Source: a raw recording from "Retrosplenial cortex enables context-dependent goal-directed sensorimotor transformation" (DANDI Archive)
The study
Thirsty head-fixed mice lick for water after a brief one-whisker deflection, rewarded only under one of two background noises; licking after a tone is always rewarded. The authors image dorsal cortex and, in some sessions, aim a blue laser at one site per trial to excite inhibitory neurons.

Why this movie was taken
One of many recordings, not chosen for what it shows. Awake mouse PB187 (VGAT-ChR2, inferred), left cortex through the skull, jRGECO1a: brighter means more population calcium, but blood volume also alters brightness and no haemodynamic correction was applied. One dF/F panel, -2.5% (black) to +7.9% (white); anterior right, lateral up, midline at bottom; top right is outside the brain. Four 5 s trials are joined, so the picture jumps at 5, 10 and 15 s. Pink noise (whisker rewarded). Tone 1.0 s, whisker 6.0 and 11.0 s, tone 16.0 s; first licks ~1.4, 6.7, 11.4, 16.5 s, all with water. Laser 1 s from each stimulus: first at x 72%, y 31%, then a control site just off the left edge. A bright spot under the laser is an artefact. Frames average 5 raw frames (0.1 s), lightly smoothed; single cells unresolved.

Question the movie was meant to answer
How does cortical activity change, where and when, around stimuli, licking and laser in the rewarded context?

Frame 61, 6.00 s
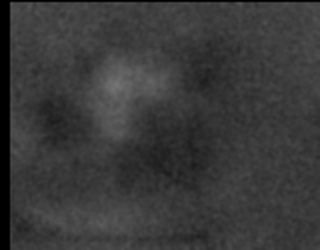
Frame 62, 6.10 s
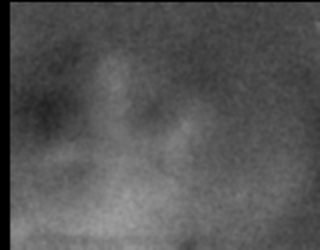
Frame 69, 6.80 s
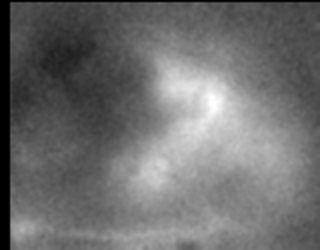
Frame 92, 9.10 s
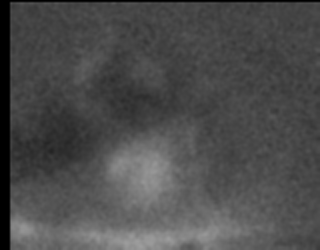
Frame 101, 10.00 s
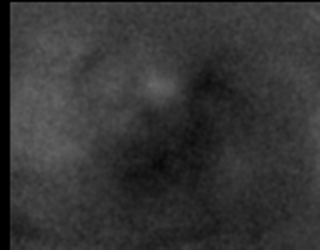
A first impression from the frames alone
Suppression under control light shifts laterally while the light stays on. In frames: near light onset the dark locus lies mid-posterior, in probable visual cortex (6.0-6.1, 11.1, 16.2 s). By 0.2-0.4 s it includes or centres on a more lateral locus (6.2, 11.3, 16.4 s), which is the one left at 6.8, 11.8 and 17.0 s. The more medial part recovers with the light still on. The notes describe both places but not the shift. A fixed light exciting inhibitory neurons should give a fixed footprint. Inference: cue- or movement-related drive may overcome weak inhibition medially, or the lateral dip may be a separate network or vascular effect, so the control trial may perturb cortex in two phases.

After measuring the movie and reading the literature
Off-brain control light leaves two posterior dark patches
With a blue laser parked just off the brain as a control, two patches at the back of the cortex dimmed; in one of three trials the darkness seemed to slide sideways, but the patches dimmed at nearly the same time and why one recovered first is not settled.

The blue beam in these control trials was parked off the brain, yet the back of the cortex dims. The first reader saw the dark patch move from a medial to a lateral place while the light stayed on.

That holds clearly in one of three trials. In the 6 s trial the deepest point moves about 1.6 mm laterally by 0.2 s and stays there until the light ends. In the 11 s trial both patches stay dark for about 0.7 s. In the 16 s tone trial the medial darkness came before the light and was partly clipped to black. The lateral area was already dim in the first frame of both whisker trials, so it deepens rather than arrives. It rebounds within 0.1 s of light-off in all three, which argues against slow blood flow.

Without licking, both areas fall in six of six control-light trials in three mice, and in this mouse the lateral one recovers first. The medial area is brighter than the lateral in four of four lick trials and dimmer in six of six no-lick trials. That fits one footprint whose darkest part depends on other activity, and a two-phase perturbation is not needed.

The cause is not settled. The simplest story is that licking refills the medial area more. It fails its test: in three of three no-laser lick trials the lateral area rises more than the medial one, and adding maps misplaces the minimum. What differs in this mouse is the lateral area: it falls in three of three lick trials with control light and rises in five of five without. Light plus licking may hold it down, or sessions and contexts may differ. The one lick trial in PB189 shows no lateral dip. Spontaneous dips without laser can be as deep, so depth alone proves little. The lateral dip peaks away from the laser edge, so a remote network effect is possible but unproven. A tdTomato mouse shows no comparable dip. ChR2 is inferred, partly from such responses.

Averaging five raw frames hides the order of onset. Per-pixel baseline subtraction cannot move a dip in time, but clipping affects the tone trial.

The source paper calls these trials 'non-stimulated' and uses them as reference; no footprint was found in the text read, and its figures could not be viewed. Photoinhibition reaching over 1 mm beyond the light is known (PMC6892606). The practical point is that this off-brain control is probably not neutral in these three mice. Few single trials and confounded sessions keep the interest modest.

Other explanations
1. Separate network effect that holds L down during licking (about 25%; overlaps with the best explanation). For: L rises in 5 of 5 PB187 lick trials without control light but falls in 3 of 3 with it; along the lateral row the dip peaks at x 63-80, not nearest the laser edge; in no-lick trials the minimum also visits L briefly (PB187 +0.3 to +0.4 s; PB185 +0.2 and +0.4 s). Against: 0 of 1 in PB189 (L +0.3); onset order with V unresolved; light spread, expression and window clarity not measured.
2. Spontaneous fluctuation plus baseline choice (about 15%). For: V falls about 3-4 in a no-laser, no-stimulus trial, no-laser L windows reach -3.4, V was dark before light at 16 s. Against: L rebounds at light-off in 3 of 3; V and L both fall in 6 of 6 no-lick control-light trials.
3. Slow haemodynamic effect (about 5%). Against: recovery within 0.1 s at light-off; no similar posterior dip in tdTomato, 0 of 3 trials. That mouse probably lacks ChR2, so opsin-driven blood changes are not excluded.
4. Optical effect of blue light on jRGECO1a (about 5%). The paper describes local photo-activation without widespread inhibition in jRGECO1a-only mice, but not for this off-brain site.
5. Ordinary lick- or cue-related suppression of L: very unlikely in PB187, 0 of 5 lick trials without control light.

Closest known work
Nearest opened: PMC6892606: in VGAT-ChR2 mice, photoinhibition spreads more than 1 mm beyond the light through loss of recurrent drive, is delayed only about 10 ms at 2 mm, and rebounds at offset. Same: suppression beyond the intended light, fast spread. Left as new: an off-brain control beam, two posterior loci, and a lick/no-lick difference in which looks darker.
PMC13313688 (source, opened): inactivation has diverse remote effects; the off-brain beam is treated as the control.
PMC11543908 (opened): laser light excites contralateral visual cortex through retinal light in mice without opsin. Same: unintended light effect on visual cortex. Differs: excitation, not suppression.
PMC4686123 (abstract only): retinal activation as an optogenetic artefact.
PMC8324299 (abstract only): widespread movement-related activity across dorsal cortex.
PMC8285666 (abstract only): task-evoked suppression of orofacial cortex; a different area.

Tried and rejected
Raw darkest pixel as tracker: confounded by a pre-existing, clipped dark patch at 15.6-16.1 s. Claim that licking refills V more than L: rejected as a general account, because without control light L rises more. Additive model: F coefficients stay positive in the whisker trials (0.47-1.1), but r2 is 0.29-0.76, falls to about 0.2 in the tone trial, and the predicted minimum is misplaced. V step at light-off: +1.7 in the tone trial but -0.7 and +0.2 in the whisker trials, so continuing medial inhibition is not shown. V versus L onset: within one 0.1 s frame, not resolvable. V-L null: 2 of 3 PB187 lick trials exceed this movie's range (maximum 0.79), none exceeds the other6 range (3.95) or the no-laser range (2.33). Processing: the per-pixel percentile subtraction is constant in time and cancels in the differences; splices fall 1 s before onset; black clipping affects V in the tone trial only; 5-frame averaging hides fast order. Two literature searches found no match.

